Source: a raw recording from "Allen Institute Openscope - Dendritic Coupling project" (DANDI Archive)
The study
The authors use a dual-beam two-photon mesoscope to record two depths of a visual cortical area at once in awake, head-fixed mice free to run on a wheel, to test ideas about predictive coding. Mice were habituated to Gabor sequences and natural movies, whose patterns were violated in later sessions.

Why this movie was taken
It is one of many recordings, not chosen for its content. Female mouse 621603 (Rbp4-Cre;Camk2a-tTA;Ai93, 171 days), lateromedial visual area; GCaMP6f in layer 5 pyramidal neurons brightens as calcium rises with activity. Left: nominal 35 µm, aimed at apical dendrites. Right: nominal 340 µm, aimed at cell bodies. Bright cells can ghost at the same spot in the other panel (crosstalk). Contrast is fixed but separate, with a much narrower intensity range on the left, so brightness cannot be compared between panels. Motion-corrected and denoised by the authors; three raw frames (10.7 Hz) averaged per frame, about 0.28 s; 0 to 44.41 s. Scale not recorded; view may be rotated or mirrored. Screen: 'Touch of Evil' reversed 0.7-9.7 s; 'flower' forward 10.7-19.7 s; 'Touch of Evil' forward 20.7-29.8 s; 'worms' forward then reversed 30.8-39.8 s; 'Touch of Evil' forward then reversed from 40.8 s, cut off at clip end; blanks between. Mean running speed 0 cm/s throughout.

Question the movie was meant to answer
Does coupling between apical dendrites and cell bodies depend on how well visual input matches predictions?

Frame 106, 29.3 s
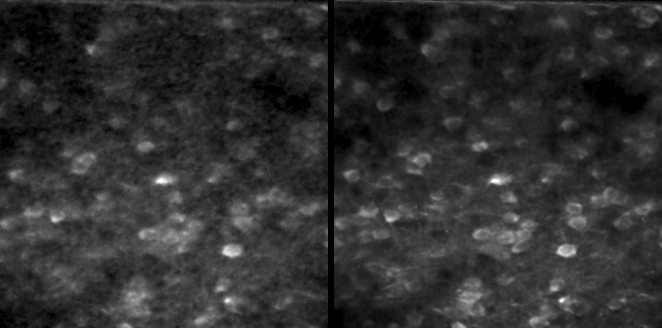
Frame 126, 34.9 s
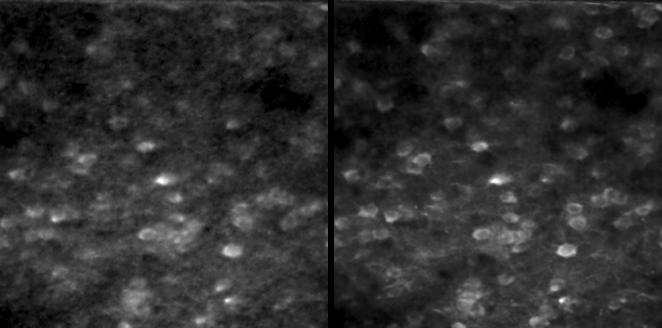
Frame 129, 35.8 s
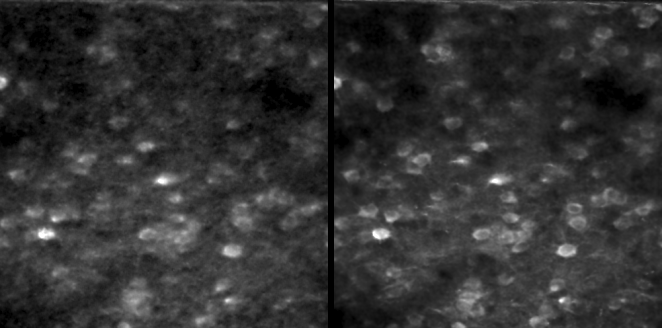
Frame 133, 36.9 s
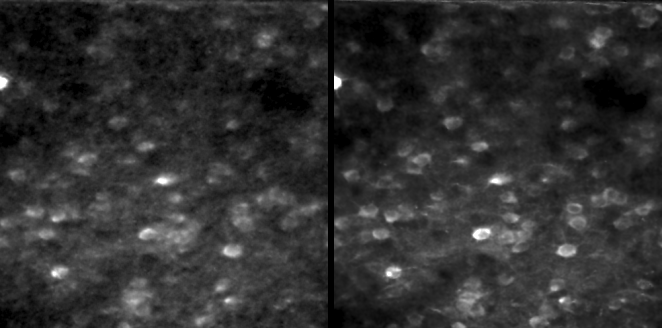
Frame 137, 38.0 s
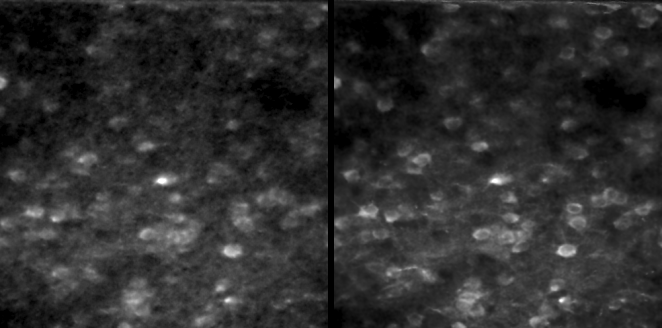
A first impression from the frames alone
One neuron fires twice in 'worms', at times that mirror each other around the probable playback reversal. Seen: the same soma (same position and shape in the close-ups, although the notes gave it two descriptions) is rim-lit at 34.1 s and again at 36.9 s, and I see no comparable burst from it in the other sampled frames. Inference: if 'worms' reverses halfway, at about 35.3 s, 34.1 s mirrors to 36.5 s. A response latency L shifts the second response to 36.5 s + 2L, so a lag of about 0.2 s (visual plus sensor rise) predicts about 36.9 s. A neuron tuned to one scene and tolerant of playback direction would give this palindromic pair. It is a concrete prediction the notes missed, since they judged 36.9 s only as 'too slow' for a response to the switch. Against it: several other cells active in forward 'worms' (the 32.7 s soma, and the 33.5-33.8 s soma above the elongated cell) show no obvious mirrored burst, so one match among many cells may be chance.

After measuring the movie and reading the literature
A cell's mirrored two bursts look like chance
One mouse visual-cortex cell fired twice at times that roughly mirror each other around the probable moment a film clip reversed, but one such cell among 69 is what chance gives half the time, and the same cell was silent at that part of the film three days earlier.

The first reader saw one layer 5 soma brighten twice during the 'worms' film, at times mirrored about the probable reversal, and proposed a neuron tuned to one scene whichever way the film runs. The decisive test, all 'worms' trials of the session with the exact reversal time, cannot be run here.

The bursts are real and come from one cell: frame 123 (34.1 s, z 14.9) and frame 133 (36.9 s, z 21.3), with difference images correlating 0.92. A third rise at 21.8 s belongs to its neighbour. The midpoint, 35.47-35.61 s, fits a reversal at 35.3 s plus about 0.2-0.3 s. That reversal time is assumed; the record says only 'forward then reversed'.

The scene-tuning reading is not supported. Of 69 active cells, 14 fired in the first half, 12 in the second and two in both, about what independence predicts. Only the target mirrors within a half-second lag, and shuffled cell identities give at least one such cell half the time. Over nine forward/reversed trials, in four movies from three mice, there are five mirrored cells against 3.9 expected (p 0.35). My first population test was positive (0.219, p 0.007), but it depended on cells firing at the turn itself: without those five cells it falls to 0.057, p 0.30.

These nulls are limited. If 20% of forward-active cells were truly mirrored, the one-trial count would detect it only 63% of the time, and plain film repeats were significant in only one of the pairs tested. They cannot rule out one tuned cell.

The most direct evidence comes from the same mouse three days earlier. The field registers well (0.79), and the soma is recognised by its footprint when it fires at 15.9 s (0.81). At the stretch of 'worms' that preceded the first burst it stays at baseline (z -0.9 to -0.5), while the cell beside it begins to fire. This is one trial, at a slightly different depth, where the cell's largest rise was also smaller. In the Gabor session the soma bursts at 33.2 s and 19.3 s, with no 'worms' on screen.

My account is sparse firing with coincidental mirror timing (about 80%, inference). What drove each burst is untested. A scene-tuned but unreliable or new response remains possible, about 10%.

I found no paper from this dandiset. The nearest I opened reports sparse film-locked episodes with unstable gain in mouse V1 (PMC8397750); only direction-tolerance would be new, and it is not shown.

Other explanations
Scene-tuned, direction-tolerant neuron (first reader): for, mirrored midpoint with about 0.17-0.31 s lag; against, silent at the same stretch in 1 of 1 trial, mirrored cells at chance (1 of 69), population mirror not significant; about 11%. 
Separate visual responses to different content in the two halves, or to the reversal: the second burst is about 1.6 s after the assumed switch, slow for a switch response; different content is untestable with one trial; about 7%. 
Two overlapping somata: excluded by footprints (0.92 raw, 0.96 smoothed). 
Motion, focus, splice or denoising artefact: local to one soma, ring nearly unchanged, decay over 2-3 frames; under 2%. 
Running: wheel speed 0 throughout. Arousal and eye movement are not recorded and could set burst times within any of these.

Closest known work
Nearest: PMC8397750 (opened, passages): mouse V1 excitatory neurons give sparse episodes at fixed times in repeated natural films, with gain unstable across weeks. Same: sparse bursts during film. Differs: V1, many repeats, and no reversed playback in the passages returned. What would be left as new is direction-tolerance of such an episode, which is not shown here. 
PMC10619982 (opened, passages): visual cortical cells keep film-segment selectivity when frames are scrambled. Differs: scrambled, not reversed; spikes, many trials. 
PMC10860604 (opened, passages): same programme, pattern violations in somata and dendrites. Differs: Gabors and flow squares. 
PMC7366664 (opened, passages): natural film and motion responses across mouse visual areas; nothing on reversed films in the passages. 
PMC10192216, PMC8513454, PMC6974354 (not opened, abstracts only): earlier dataset; straightening of natural sequences in macaque V1; soma-tuft coupling in layer 5.

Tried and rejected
First population mirror test: 0.219, cell-shuffle p 0.007, above all circular shifts (p at its floor, 0.08), and 0.175 without the target. Rejected after a direct check: its windows nearly touched at the reversal, and removing the five cells with an event at 34.9-35.8 s cuts it to 0.057, p 0.30, and to -0.02, p 0.79, without the target too. Caveat: that removal could also discard true mirrored cells near the turn. It was one of 17 tests. 
Other results of that set against a pure null: 'flower' reversed then forward in rec_15985180, 0.171, cell-shuffle p 0.03, peaking at the longest lag tried (0.5 s); same window fault, not followed up, and 0 mirrored cells by count. 
Repeat controls: 'worms' forward repeated in rec_15985468 gave 0.164, p 0.02, so the method can find a repeat; the four other repeats (three in a check at p 0.20-0.28, one at 0.49) and the cross-session 'worms' repeat (0.052, 26% of start times as high) did not. Film-locked responses in general are therefore barely measurable with single trials. 
In rec_15983738 the neighbouring soma fires at 44.1-44.4 s and could be mistaken for the target; footprint correlation 0.04. 
rec_15985837 was not opened (Gabors, other mouse).

